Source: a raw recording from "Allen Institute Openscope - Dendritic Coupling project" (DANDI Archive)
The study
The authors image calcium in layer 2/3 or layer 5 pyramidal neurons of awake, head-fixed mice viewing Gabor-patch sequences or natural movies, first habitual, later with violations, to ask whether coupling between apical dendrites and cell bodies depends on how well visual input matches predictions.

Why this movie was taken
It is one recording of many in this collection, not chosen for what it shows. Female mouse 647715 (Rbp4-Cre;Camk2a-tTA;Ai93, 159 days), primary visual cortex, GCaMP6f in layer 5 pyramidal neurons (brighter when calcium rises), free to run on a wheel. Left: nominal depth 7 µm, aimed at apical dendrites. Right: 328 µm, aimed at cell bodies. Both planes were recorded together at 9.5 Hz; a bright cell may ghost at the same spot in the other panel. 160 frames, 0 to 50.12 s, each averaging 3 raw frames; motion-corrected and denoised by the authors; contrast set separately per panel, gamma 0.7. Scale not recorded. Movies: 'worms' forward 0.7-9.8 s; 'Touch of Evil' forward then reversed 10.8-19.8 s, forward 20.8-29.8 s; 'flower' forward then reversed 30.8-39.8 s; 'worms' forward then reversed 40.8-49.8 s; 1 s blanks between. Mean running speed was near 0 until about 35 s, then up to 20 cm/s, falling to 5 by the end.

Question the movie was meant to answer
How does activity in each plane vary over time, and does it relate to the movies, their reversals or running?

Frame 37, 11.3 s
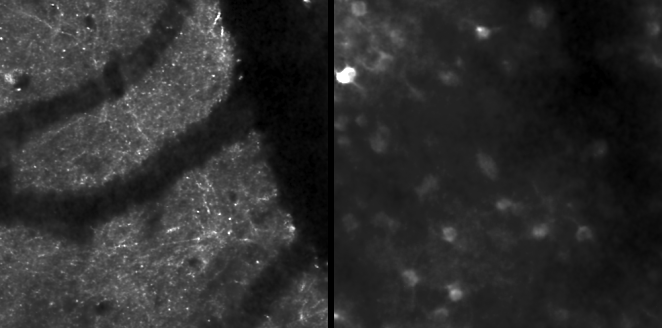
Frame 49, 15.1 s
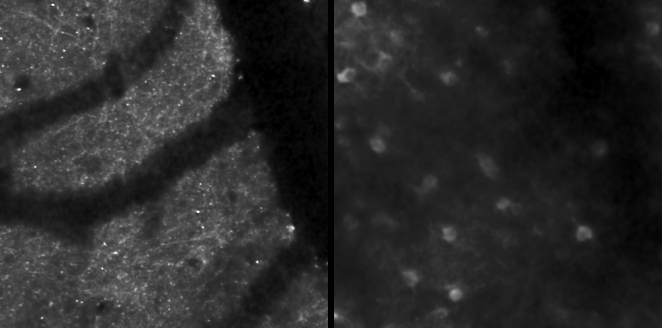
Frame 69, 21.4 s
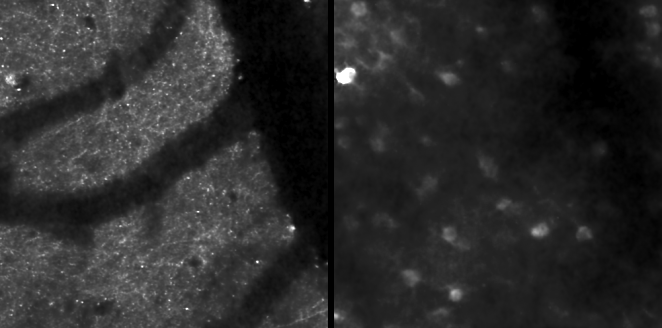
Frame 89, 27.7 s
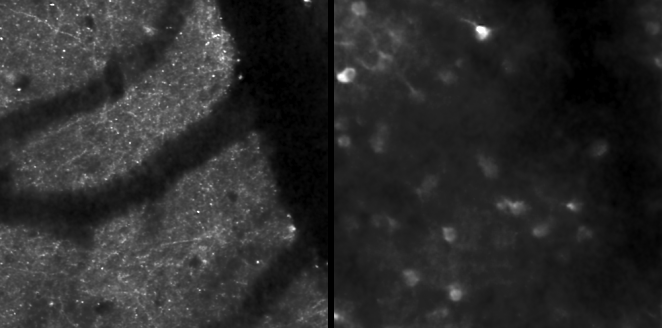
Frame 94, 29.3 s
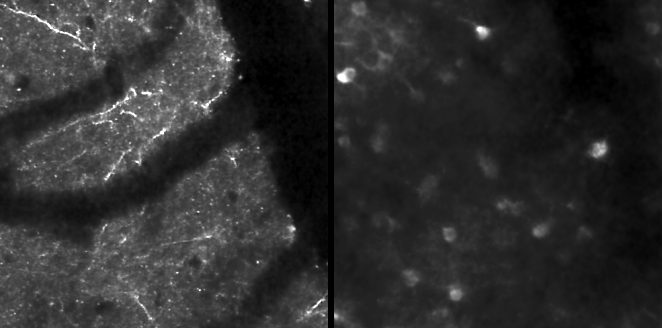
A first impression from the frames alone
Edge pair is active almost only during the two 'Touch of Evil' showings. Seen: the pair is dim through the first 'worms' clip. It flares at 11.3 s, about 0.5 s into 'Touch of Evil', then stays raised and bursts repeatedly (16.1, 19.2, 21.4, 23.6, 26.8 and about 29 s). It is dim by 31.2 s and stays low through 'flower' and the second 'worms'. This roughly 19 s active epoch matches the two consecutive showings of one clip, and the mouse was nearly still. Earlier notes looked for single preferred images; selectivity for a whole clip, or a slow up-state of the cell, fits the many bursts better. The bursts evoke little sampled tuft signal, so basal drive is possible (inference). Caution: the showings are adjacent, so this is one on-period, and the pair rises again at 50.1 s, just after 'worms' ends.

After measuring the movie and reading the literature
One neuron fires for one film clip
A deep-layer neuron in a mouse's visual cortex fired in bursts during 4 of 4 showings of one film clip and in none of 6 showings of two other clips, apart from small blips, across two recordings three days apart, if the cell matched between the two days is the same one.

A bright soma at the edge of the cell-body plane is active almost only while the mouse watches 'Touch of Evil'. The first reader saw this correctly. In raw units its mean is 731 and 786 in the two showings and 565-584 in 'worms' and 'flower', with a flat background and negligible motion. About 86% of its event signal falls in the two showings. Exceptions are a small rise at 'worms' onset and another at 50.1 s in a blank. The two touching bodies rise and fall together and cannot be told apart.

This movie alone cannot separate clip preference from a chance active period, because the excerpt joins the two showings. Another recording of the same mouse, three days earlier, can test it. A matching soma lies at the same edge. It is active in 2 of 2 'Touch of Evil' showings and quiet in 3 of 3 'flower' showings. In total that is 4 of 4 against 0 of 6, but only the second recording is independent, and with five clips its relabelling test cannot go below p = 0.1; circular shifts give p = 0.019. 'Worms' is compared in one recording only. The mouse ran throughout the earlier recording, so running does not explain the pattern. With blanks and Gabors the matched cell gives four brief events.

Burst times partly repeat. The forward showings on the two days correlate at 0.73-0.76, the best of 30 shifts, and better than any of 33 other spots (0.57 at most). Much of this is the burst at clip onset. Without it the match is 0.64, ranked first or second of 25, and the same-day match of forward with forward-then-reversed drops to 0.42-0.46, ranked third or fifth. A burst near 8 s is strong on one day and nearly absent on the other. So drive by particular moments is favoured over a general response to the clip, but not established. That image content is the cause, and that the cell is the same, are inferences; eye position was not available.

Basal drive is untested. The soma ghosts into the tuft panel, distant tuft pixels covary with it in this movie, and in the other session the pixel count shows no excess.

The dataset record reports no such cell, and no paper on this dataset was found. The behaviour is well known: V1 cells answer this film in several brief episodes, fixed in time and changing in strength across weeks (PMC8397750), and keep their tuning whether mice run or not (PMC10619982). Clip-dominant spots exceed shifted controls in 2 of 4 recordings, not including this one. This is one replicated example of ordinary natural-movie selectivity, in layer 5.

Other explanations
1. Slow up-state overlapping ToE by chance (about 0.08). For: one continuous raised period here; label test in the other session is limited to p 0.1. Against: on-off-on with the clip there, and timing match across days.
2. Drive by the clip as a whole (contrast, luminance, or its onset) rather than moments (about 0.15). For: all ToE showings, reversed parts included, evoke activity; the onset burst recurs in all four, and later timing weakens when it is left out. Against: separate later bursts near 2.5-2.8 and 5-6 s in both forward showings.
3. Wrong match of cells across days (about 0.1, overlapping with the others). For: depth, session and orientation differ slightly; shape differs a little. Against: local registration, edge position, best trace match of 34 candidates.
4. Running or arousal (about 0.03). For: running starts after 35 s here when the cell is quiet. Against: the other session.
5. Motion, focus, denoising, averaging, excerpting or display (about 0.03). Three-frame averaging and the authors' denoising blur burst timing by about 0.3 s but cannot make clip-wide differences; saturation clips peaks; motion is small. The 50 s excerpt does matter: it is what joins the two ToE showings into one period.
6. Basal drive without the tuft: cannot tell. Correlated tuft pixels in this movie (could be other cells driven by the clip); no excess in the other session (62 pixels, p 0.15), though its mean correlation is above null (0.09).

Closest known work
Nearest: PMC8397750 (opened at passages). V1 excitatory neurons watching a 30 s 'Touch of Evil' clip answer in sparse episodes, usually several per cell, fixed in time and varying in strength independently across weeks. Same: film, discrete bursts, episodes kept across days with one changing strength. Differs: Emx1-Cre GCaMP6s, one clip, 30 repeats, no comparison of clips or reversal in the passages read.
PMC10619982 (passages): 97% of V1 units tuned to ToE, mean 10.4 fields per V1 cell, tuning intact in still and running mice. Differs: electrophysiology, scrambled rather than reversed frames.
PMC8397766 (passages): V1 peaks to ToE are gained and lost over weeks, across layers. Differs: single intact clip.
PMC8856714 (passages): the same Rbp4 Ai93 line among others, several clips, population measure and decoding far above chance. Differs: no single-cell clip preference in the passages read.
PMC6974354 (passages): strong soma-tuft coupling in V1 L5; bears on the tuft remark; gratings.
Left as new: one layer 5 example with two comparison clips and partial reversal.

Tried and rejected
Slow up-state as main account: disfavoured by the second session. Two independent cells: none found. Motion, focus: rejected. Running: rejected. Tuft silence: undecided. Population: this cell has the highest ToE fraction of 41 spots here (0.86, median 0.21), but in rec_15984616 its 0.84 is close to other spots (0.83, 0.77). Clip-dominant spots against shifted controls: 3 of 41 here (null mean 3.7, p 0.75), 11 of 33 in rec_15984616 (p below 0.002), 5 of 79 in rec_15985456 (p 0.10), 20 of 69 in rec_15985721 (p below 0.002). So clip preference exceeds chance in 2 of 4 recordings and not in the main one; spots are not curated cells and share population activity, which independent shifts ignore.

